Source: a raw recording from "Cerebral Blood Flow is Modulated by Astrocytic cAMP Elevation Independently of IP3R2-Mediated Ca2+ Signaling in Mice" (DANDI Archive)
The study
Astrocytes wrap the brain's blood vessels. The authors ask whether raising astrocyte cAMP changes vessel diameter, and whether that needs calcium release through the IP3 receptor type 2 (IP3R2). bPAC, a bacterial enzyme that makes cAMP under blue light, was expressed in mouse cortical astrocytes by AAV.

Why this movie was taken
It is one of many recordings comparing IP3R2 knockout and wild-type mice; it was not chosen for what it shows. Awake female IP3R2 knockout with bPAC, 15 weeks; somatosensory cortex from above, one-photon macroscope. Albumin-mScarlet labels plasma, so surface vessels are bright. Left: fluorescence. Right: smoothed change from the first 14 s, -5% black to +5% white, mid-grey none. Bright lines along both walls mean widening, dark lines narrowing, one of each movement. Blue light 14.2 to 15.2 s; any dimming of all vessels during it is light leak. Excerpt of a longer recording, 0 to 89.4 s, 150 frames about 0.6 s apart, each averaging three raw frames. Small sideways shifts were corrected and broad brightness changes divided out; slow, even brightening of all vessels can come from background bleaching. Scale not recorded; vessel types not labelled.

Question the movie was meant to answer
Without IP3R2, do surface vessels change diameter after the blue-light pulse, and if so which, when and in which direction?

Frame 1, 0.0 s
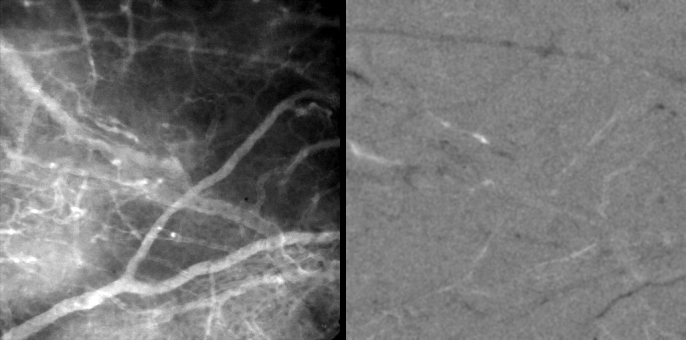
In this awake mouse, the pial vessels on the cortical surface are at rest, 14 s before astrocyte cAMP is raised. Albumin-mScarlet fills the plasma, outlining a smooth, forked vessel that is probably an artery, since one branch crosses a broader, fainter, probably venous trunk. Arterial smooth muscle sets diameter, and so blood flow, by contracting and relaxing; veins carry little muscle and mostly follow pressure and volume. Astrocytes, unseen here, press endfeet against penetrating vessels and form the glia limitans under the pial ones, close enough to signal to the muscle.

Blue light will make bPAC produce cAMP in the astrocytes. Because IP3R2 is the main receptor releasing calcium from their internal stores, its knockout asks whether cAMP can change vessel tone without that release. If so, possible routes include shifts in astrocyte metabolism, potassium or diffusible vasoactive molecules.

The vessels now sit near their baseline average. The faint bright lines on the forked vessel lie mostly along one wall, so they suggest slight brain movement more than widening. Dark traces along an upper vessel and near the lower edge, and a few bright patches, are probably also movement or flow fluctuations, typical of awake cortex. No light response can exist yet.

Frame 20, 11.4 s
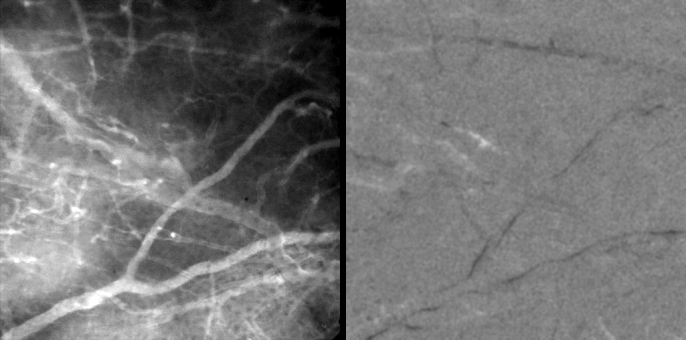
Before any light, the forked vessel is already changing tone, which supports calling it an artery. Lines along its walls brighten at about 1.8 s, fade by 3.6 s, and are dark along its stem and both branches by 11.4 s, suggesting slight widening, then slight narrowing below baseline. The faint lines at 0 s may therefore have been the start of that widening rather than movement. In awake cortex, arterial muscle shows spontaneous slow vasomotion and follows arousal and local activity, so either could drive this; residual movement may contribute where only one wall changes.

The probable vein and its tributaries behave differently: their lumens dim at 3.6 s and brighten at 6.0 and 9.6 s without paired wall lines. This probably reflects a shifting mix of red cells and labelled plasma. A small vessel beside them flips between bright and dark within seconds, probably from uneven red-cell flow.

Any cAMP effect must outlast or exceed these swings.

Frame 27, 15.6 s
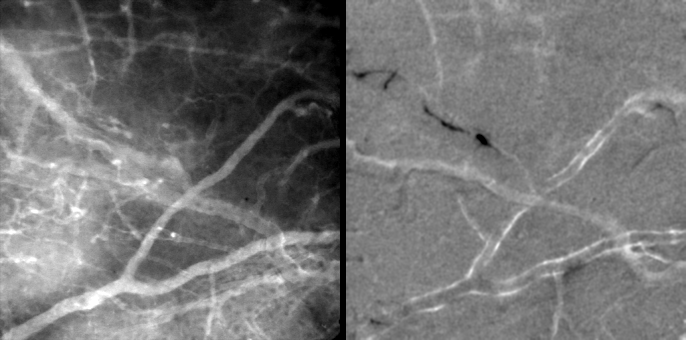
The artery is now widening, within about 1.5 s of the start of the light. Its spontaneous narrowing had faded by about 12 s, and its walls were near baseline at 13.2 s. At 15.6 s, just after the light ends, paired bright lines follow the stem and both branches, so smooth muscle is probably relaxing along the whole tree. The branches are already about 7 to 10% wider, beyond the 2 to 5% of the swing near 1.8 s. The dimmer arterial lumen at 14.4 and 15.0 s, without clear wall lines, is probably light leak, not constriction.

If bPAC's cAMP drives this, astrocytes can relax arteries without IP3R2. The onset is not too fast for that: in hippocampal neurons, bPAC-driven currents peaked within about 1.2 s [PMC8522238]. However, arousal by the flash or direct relaxation of muscle by blue light [PMC5290324] fits equally well, and chance vasomotion is less likely at this size; duration will help separate them.

A venous tributary brightens by 14.4 s and the signal spreads along the trunk by 15.6 s without paired walls, probably plasma-rich blood passing through. Nearby small segments stay dark for over a second, perhaps packed with red cells; similar flicker preceded the light.

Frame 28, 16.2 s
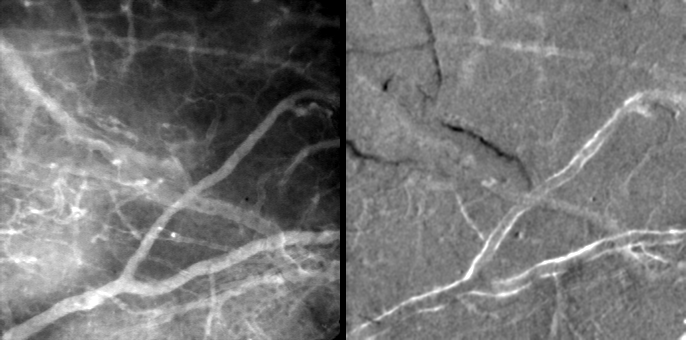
The artery is still widening about 1 s after the light ended, with no sign of reversal. The lines on both walls are brighter and more continuous along the two branches, which are now about 11 to 15% wider, roughly three times the largest swing before the light. On the stem, the widening is about 8% and the brightening stronger along one wall, and tissue away from the artery shifts slightly too, so brain movement, perhaps from a startle, adds to it. Because the whole tree changes together, its smooth muscle is probably relaxing under a shared signal, and chance vasomotion is an unlikely source at this size and moment; cAMP, arousal and direct light action cannot yet be separated. A slim vessel joining the artery also stays bright, perhaps a side arteriole dilating or filling with plasma.

The small vessels beside the probable vein are carrying passing blood rather than constricting. In one, the dark segments merge and the front advances toward the trunk while the rear clears, as expected of a red-cell-rich column draining downstream. The venous tributary that was bright at 15.6 s is now dark at its far end, and the trunk's signal has faded, which fits the earlier reading of a transient plasma-rich slug.

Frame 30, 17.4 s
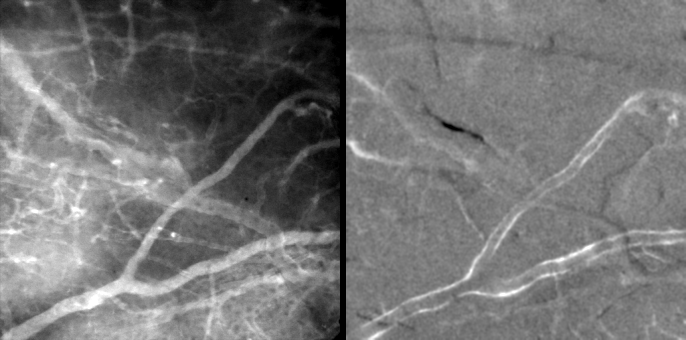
The artery reaches its widest about 1.6 s after the light ended and is already narrowing back by 17.4 s. At 16.8 s both walls brighten along the stem, so smooth-muscle relaxation explains it better than sideways movement, and the tree is about 11 to 15% wider than at rest. By 17.4 s the widening has fallen by about a third in the stem and both branches, most in the far part of the upper branch. The muscle is therefore regaining tone along the whole tree within a second of the peak. This dilation is about three times as large as the swing before the light, so a response to the light pulse, through cAMP, startle or direct action on muscle, is likelier than chance vasomotion.

The venous tributary, dark at its far end at 16.2 s, refills brightly from that end by 17.4 s while a dark patch lingers where it meets the trunk, consistent with plasma-rich blood following a red-cell-rich slug. In the small vessel beside the trunk, the first dark column drains and another replaces it by 16.8 s. Its leading end has not advanced by 17.4 s, suggesting that red cells briefly stalled there.

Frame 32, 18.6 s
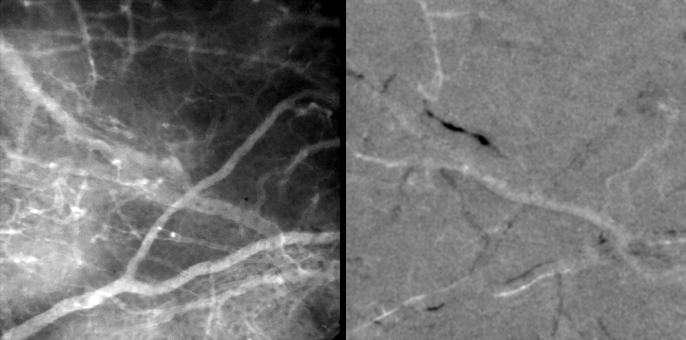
The artery's widening after the light has now fully reversed. The paired wall lines almost vanish along the upper branch and weaken along the stem by 18.0 s, and by 18.6 s the upper branch is slightly narrower than at rest. The lower branch now has one bright and one dark wall, which fits slight sideways movement rather than dilation. The fall from peak to baseline took just under 2 s and ran through several frames, so smooth muscle recontracting explains it. The event resembles the spontaneous one near 1.8 s in being brief, but it was about three to four times as large and began with the light, so the pulse probably triggered it. In neurons, bPAC-driven currents decay with a half-time of about 10 s [PMC8522238]; if astrocytes are similar, cAMP should outlast this dilation, which favours a startle or direct light effect over cAMP, though a slower cAMP effect could still follow.

Plasma-rich blood from the bright tributary now fills the venous trunk past the artery crossing, brightening the lumen without paired walls. Beside it, the dark red-cell column still barely advances, while the vessel leading toward its rear turns from dark to bright, probably with plasma.

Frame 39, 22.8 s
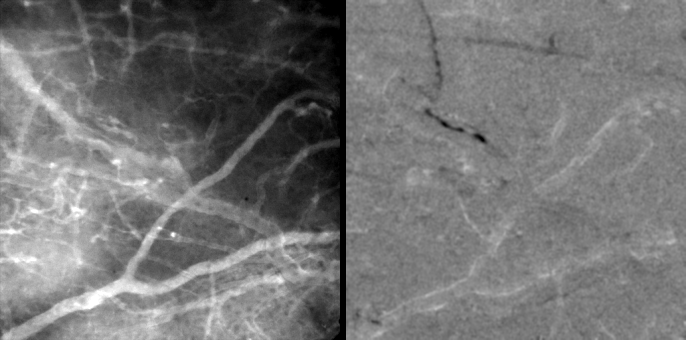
The artery has swung from its brief widening into a narrowing, and is now faintly widening again, about 8 s after the light. At 19.2 s dark lines run along both walls of the upper branch and along the stem. The lower branch darkens mainly along one wall, so some movement may add there. The narrowing, about 2 to 5% below rest, persists through 20.4 s, so the muscle overshot as it recontracted. It fades by 21.6 s, and by 22.8 s weak bright lines follow both branches and the stem.

A startle dilation followed by noradrenergic constriction could produce this sequence, as could the muscle's own rebound. The new widening could be the start of a slower, IP3R2-independent cAMP effect, but at about 2% it is still within the pre-light range.

The stalled red-cell column moves again, reaching the venous trunk by 21.6 s and leaving a short tail there at 22.2 s. Its feeding vessel turns dark, probably with more red cells, while the trunk's plasma-rich slug washes out.

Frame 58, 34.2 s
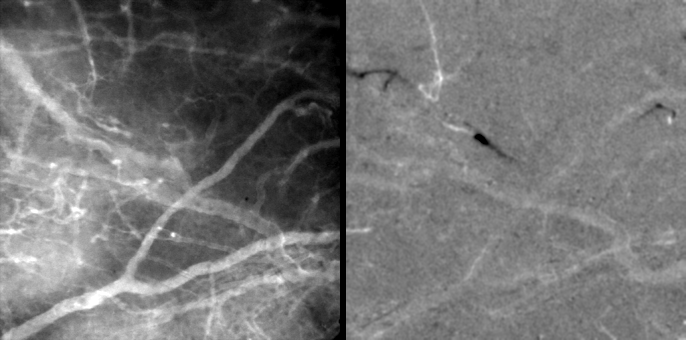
The artery keeps swinging about its resting width, without building into a sustained dilation 19 s after the light. The weak widening at 22.8 s is almost gone by 24.6 s, and the muscle then contracts slightly: thin dark lines mark both branches from about 27 to 29.4 s, a narrowing of some 2%. A clear widening follows at 30.6 and 31.2 s along the upper branch, stem and lower branch, reaching about 4 to 5%, as large as the largest swing before the light, and fades by 32.4 s. At 34.2 s only diffuse brightening remains. Brightening mainly along one wall of the stem at 30.6 s suggests some movement too. Vasomotion explains these swings well, so a slow cAMP effect has little support so far, though a small one could be hidden.

The venous trunk darkens by 26.4 s, then brightens across its lumen beyond both artery crossings at 34.2 s, probably from changing plasma content. The small vessel beside it clears its red cells and fills with plasma, until a dark spot appears midway at 32.4 s and lengthens toward the trunk while its feeder stays bright. Red cells probably enter there from a side or deeper vessel, so the column I called stalled at 17.4 s may have been such an inflow.

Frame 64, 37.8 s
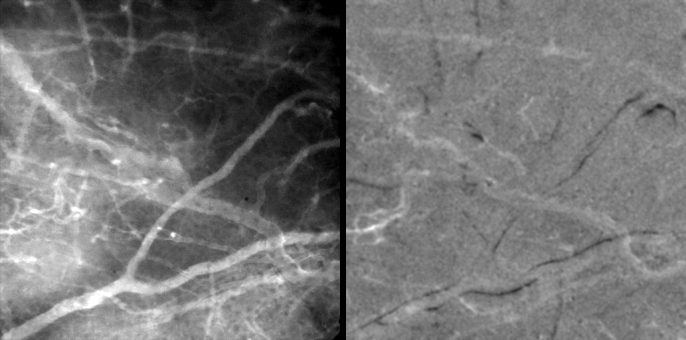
The artery has turned from faint widening to narrowing, about 22 s after the light. Its lumen is still diffusely bright at 35.4 s and near baseline at 36.0 s. Thin dark lines then appear along both branches at 36.6 s, and by 37.8 s they are stronger and extend along the stem. Each stretch darkens mainly along one wall, but the darker wall switches sides along the lower branch and no bright line lies opposite, so smooth-muscle contraction explains this better than sideways movement. It could be a delayed, IP3R2-independent constriction driven by cAMP, or another vasomotion swing like those at 11.4 and 19.2 s; persistence will help decide.

The dark red-cell column in the small vessel lengthens into the venous trunk, which darkens downstream at 36.0 s. Plasma-rich blood follows and the trunk brightens again by 37.2 s. New red cells come down the feeder and reach midway by 37.8 s, so this column, unlike the one at 32.4 s, arrives through the feeder.

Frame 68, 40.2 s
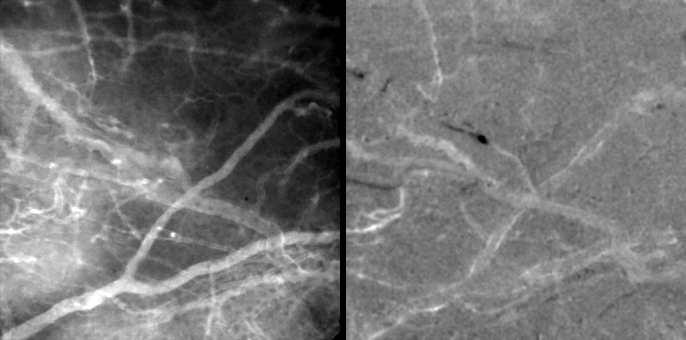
The artery has relaxed from its narrowing into a new widening, about 25 s after the light. Its dark wall lines thin through 39.0 s and are nearly gone by 39.6 s. At 40.2 s paired bright lines flank the upper branch on both sides of the vein crossing, with weaker brightening along the lower branch and stem. The narrowing therefore lasted only about 3 s, which argues against a sustained cAMP-driven constriction and fits vasomotion or arousal. A thin branched vessel at the far side of the field turns from dark to bright over the same period, perhaps an arteriole dilating with the artery, though plasma filling could look the same.

In the small vessel beside the trunk, the red cells that had reached midway drain on by 38.4 s, and plasma follows, reaching the trunk by 40.2 s. A new column comes down the feeder and gathers into a dense dark spot midway, probably where flow slows or branches join. The trunk itself dims, then refills with plasma-rich blood from upstream.

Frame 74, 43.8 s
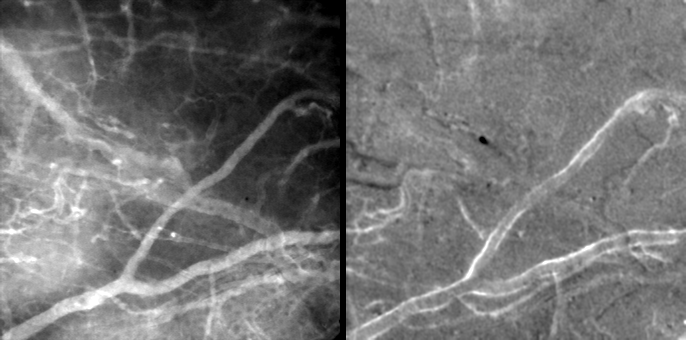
The artery is now dilating along its whole visible tree, about 28 s after the light ended. The widening at 40.2 s had nearly gone by 41.4 s, then paired wall lines reappear at 42.6 s and intensify through 43.8 s along stem and both branches, reaching about 8 to 12%. This is the first dilation to approach the one just after the light, which was about 11 to 15%, and it far exceeds the pre-light swings. One wall brightens more and the surrounding tissue shifts slightly, so movement may add a little, but the opposite wall brightens too. A slim joining vessel brightens with it, probably a side arteriole. A delayed, IP3R2-independent cAMP effect is possible; the rise over about 2 s, accompanied by a small brain shift, fits arousal or body movement at least as well.

The thin branched vessel I linked to the artery at 40.2 s has lost its brightness, so it was more likely plasma filling.

The venous trunk dims without wall lines. Beside it, the red-cell column drains, then a dark spot returns midway without a dark feeder, favouring a side or deeper inlet there over slowed flow.

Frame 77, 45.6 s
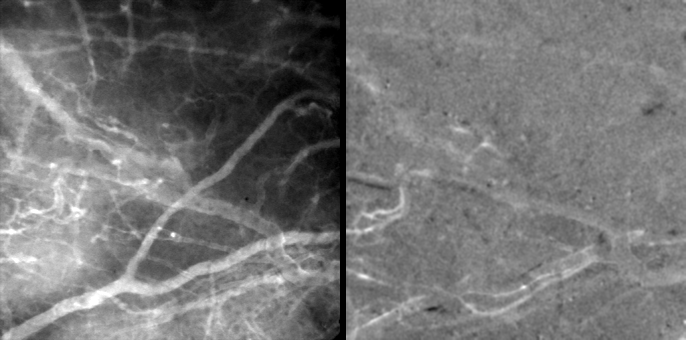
The artery's second large dilation has collapsed, about 30 s after the light. It peaks at 44.4 s, about 10 to 14% wider than at rest, slightly less than the dilation just after the light; both walls brighten along stem and branches, with the previously weaker wall catching up, so this was true widening more than movement. The lines weaken everywhere by 45.0 s and vanish from the upper branch by 45.6 s, as does the side arteriole's brightening. The lower branch keeps a bright wall opposite a short, faintly dark one, suggesting a small shift plus perhaps some residual widening. Lasting about 3 s, this event matches the first in size and course although no new light was given, so the artery can make such a dilation without a flash. That weakens a sustained cAMP effect and favours arousal or vasomotion; such a rapid rise and fall might also reflect a movement-related pressure surge passively stretching the wall.

The venous trunk brightens across its lumen past both artery crossings by 45.6 s, probably with plasma-rich blood. In the small vessel beside it, the dark red-cell spot stretches toward the trunk at 44.4 s and disperses by 45.6 s, while a forked feeder brightens behind it.

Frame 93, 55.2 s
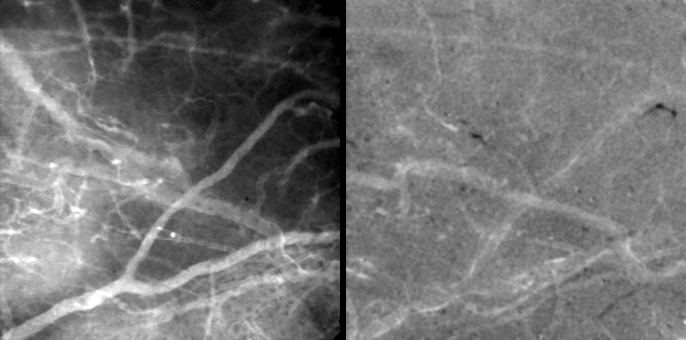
The artery has not rebuilt its strong dilation. It drifts slightly below baseline, then widens weakly again about 40 s after the light. Thin dark lines mark the upper branch and top of the stem at 48.6 s, with traces on the upper branch until 52.2 s. The lower branch is dark along one wall at its far end while brightening persists nearer the fork, so movement or uneven tone may contribute there. By 55.2 s faint paired lines follow the stem and parts of the upper branch, with diffuse lumen brightening, so smooth muscle is probably relaxing slightly. This fits continuing vasomotion better than a sustained cAMP effect.

In the small vessel beside the venous trunk, a dense red-cell column at 47.4 s stretches to the trunk by 48.6 s. Plasma-rich blood follows, first as a bright Y at 50.4 s, then down to the trunk by 52.2 s. That Y reveals a junction, supporting the side inlet I inferred earlier. The trunk brightens without clear wall lines, probably with plasma from this vessel and the looping tributary.

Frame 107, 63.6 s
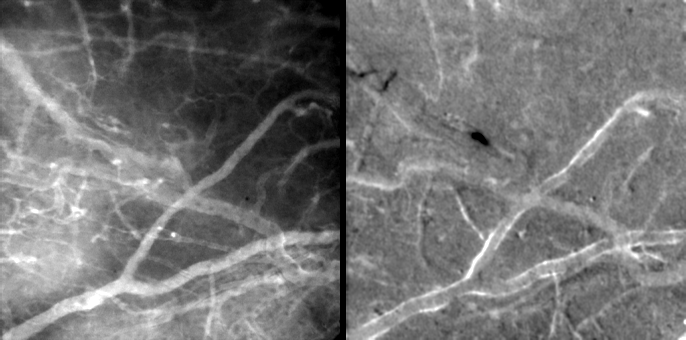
The artery is dilating strongly again along its whole visible tree, about 48 s after the light. Weak widening, clearest along the lower branch at 56.4 s, faded by 58.2 s, leaving only diffuse lumen brightening through 60.6 s. Thin paired wall lines return at 62.4 s and become intense on stem and both branches by 63.6 s. The slim vessel joining the upper branch brightens too, as at 43.8 s, supporting a side arteriole. Smooth muscle is probably relaxing throughout the tree under a shared signal. Returning to baseline first and then rising within about 2 s suggests a new arousal or movement event more than gradually building cAMP. Still, the 14 s baseline is too short to exclude rare spontaneous dilations or cAMP favouring larger swings.

The venous trunk shows no comparable paired walls. Beside it, plasma passes the junction to reach the trunk by 58.2 s, and red cells follow through the feeder at 59.4 s. A dense red-cell spot occupies the junction at 63.6 s, so flow there remains intermittent.

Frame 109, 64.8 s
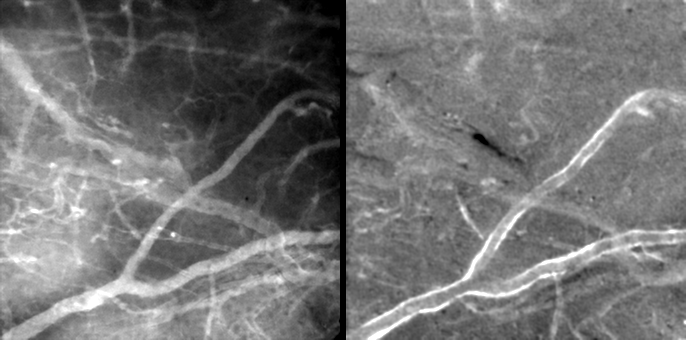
The artery has reached its widest in the recording, about 50 s after the light. The fastest widening comes between 63.0 and 64.2 s; by 64.2 to 64.8 s the stem and branches are about 13 to 19% wider than at rest and most of the tree has stopped widening. This is somewhat more than just after the light in the stem and proximal upper branch, and about equal elsewhere. The wall lines are thick and nearly continuous, and the opposite walls brighten together while the lumen between them stays comparatively grey, so true widening explains this better than sideways movement or extra plasma. The side arteriole stays bright as well. Smooth muscle is probably relaxing across the whole tree. A late, IP3R2-independent cAMP effect remains possible, but the event at 43.8 s looked similar at this stage and collapsed within about 3 s; lasting longer would set this one apart.

The veins do not widen with the artery. The looping tributary loses its brightness and darkens at its far end, and the trunk between the artery crossings fades, probably as red-cell-rich blood replaces plasma-rich blood. Beside the trunk, the red-cell spot at the junction sends a thin tail toward the trunk from 64.2 s, while the dark feeder upstream clears.

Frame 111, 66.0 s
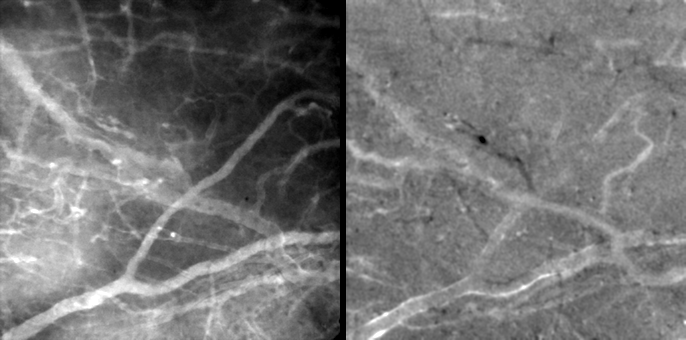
The artery's largest dilation is collapsing, about 51 s after the light. Its paired wall lines thin along the whole tree at 65.4 s. By 66.0 s they are gone from the upper branch, where only diffuse lumen brightening remains, and the side arteriole has faded too. Bright lines persist mainly along one wall of the lower branch and on the stem, which is still about 7% wide, so widening lingers longest in the parent vessel. Lasting about 3 s, like the events at 16.8 and 43.8 s, this dilation fails the duration test I set at 64.8 s. Repeated arousal, body movement or vasomotion fits better than sustained cAMP-driven relaxation.

The venous trunk brightens across its lumen past both artery crossings, without paired walls, as it did when the artery collapsed at 45.6 s. Extra arterial inflow may reach the veins with that delay, though plasma variation alone could do this. A thin curving vessel that joins the trunk near its crossing with the lower branch brightens as the artery narrows, suggesting a venous tributary. The red-cell spot shrinks as its tail drains into the trunk.

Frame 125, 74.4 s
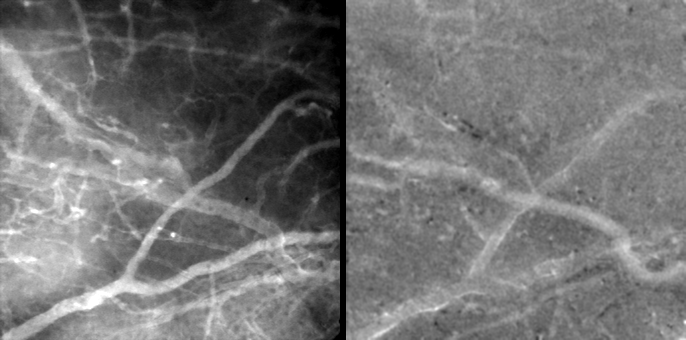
The artery has swung through a brief narrowing into another weak widening, about 59 s after the light. Thin dark lines mark one wall of the lower branch and parts of the upper branch at 67.2 s, fade by 69.0 s, and return mainly on the far lower branch at 71.4 and 73.2 s. One-sided darkening leaves movement possible, but contraction after the strong dilation is plausible. By 74.4 s faint lines edge the upper branch, with diffuse lumen brightening. This pattern still fits vasomotion rather than cAMP-sustained relaxation.

The venous trunk fades by 70.2 s, just as its looping tributary brightens at the far end, then fills past both artery crossings at 71.4 s and stays bright. No strong arterial dilation preceded this refill, which weakens the delayed arterial inflow I suggested at 66.0 s and favours plasma variation from upstream. In the small vessel, plasma replaces the red-cell spot at the junction by 70.2 s and reaches the trunk by 71.4 s.

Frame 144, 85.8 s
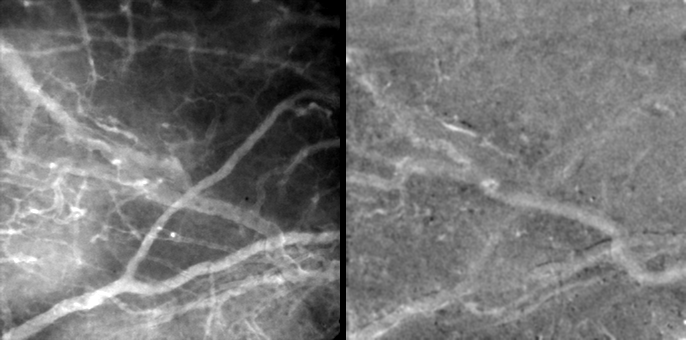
The artery stays near its baseline width about 71 s after the light, with neither a third strong dilation nor a lasting change in tone. Its lumen is diffusely bright at 78.0 s, faint wall lines edge the branches and stem at 82.2 s, and they have faded by 85.8 s. The lower branch then has one dark wall beside a brighter lumen, so slight movement explains this better than narrowing. Small vasomotion swings therefore still describe the muscle better than sustained, IP3R2-independent cAMP signalling, and the slow diffuse brightening may be bleaching of background.

The venous trunk stays bright across its lumen, most strongly from 80.4 to 84.0 s, as its tributaries alternate and then brighten together. Thin vessels elsewhere brighten at 80.4 and 84.0 s but less at 82.2 s, so a shared flow, plasma or focus fluctuation is more likely than separate dilations. In the small vessel, plasma fills the junction at 82.2 s, a dense red-cell spot occupies it at 84.0 s and clears by 85.8 s. Its intermittent flow continues, as before the light.

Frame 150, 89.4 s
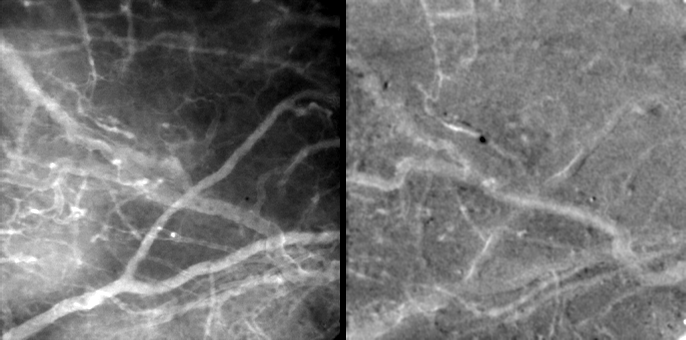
The artery ends the excerpt near its baseline width, 74 s after the light. Its lumen brightens diffusely at 87.6 and 88.2 s. At 88.8 and 89.4 s the upper branch has a bright line with a dark one beside it near the vein crossing, and thin vessels elsewhere brighten in the last frame, so a small brain or focus shift is likelier than dilation. Without IP3R2, this artery shows no sustained change: it widens by about 11 to 15% just after the light, and about as much again near 44 and 64 s, and each time it returns to rest within seconds. The first is timed to the pulse and well beyond the pre-light swings, so the light probably triggered it, by startle, direct action on muscle or cAMP. The later two show that the artery makes equal dilations without a flash, so arousal or movement explains those best. One trial without a cAMP readout cannot exclude a small or later effect.

The venous trunk remains bright across its lumen without paired walls, probably plasma-rich or partly bleaching background. At the small-vessel junction, red cells gather by 87.0 s, drain toward the trunk, give way to plasma by 88.8 s and return at 89.4 s, so this intermittent flow continues independently of arterial tone.

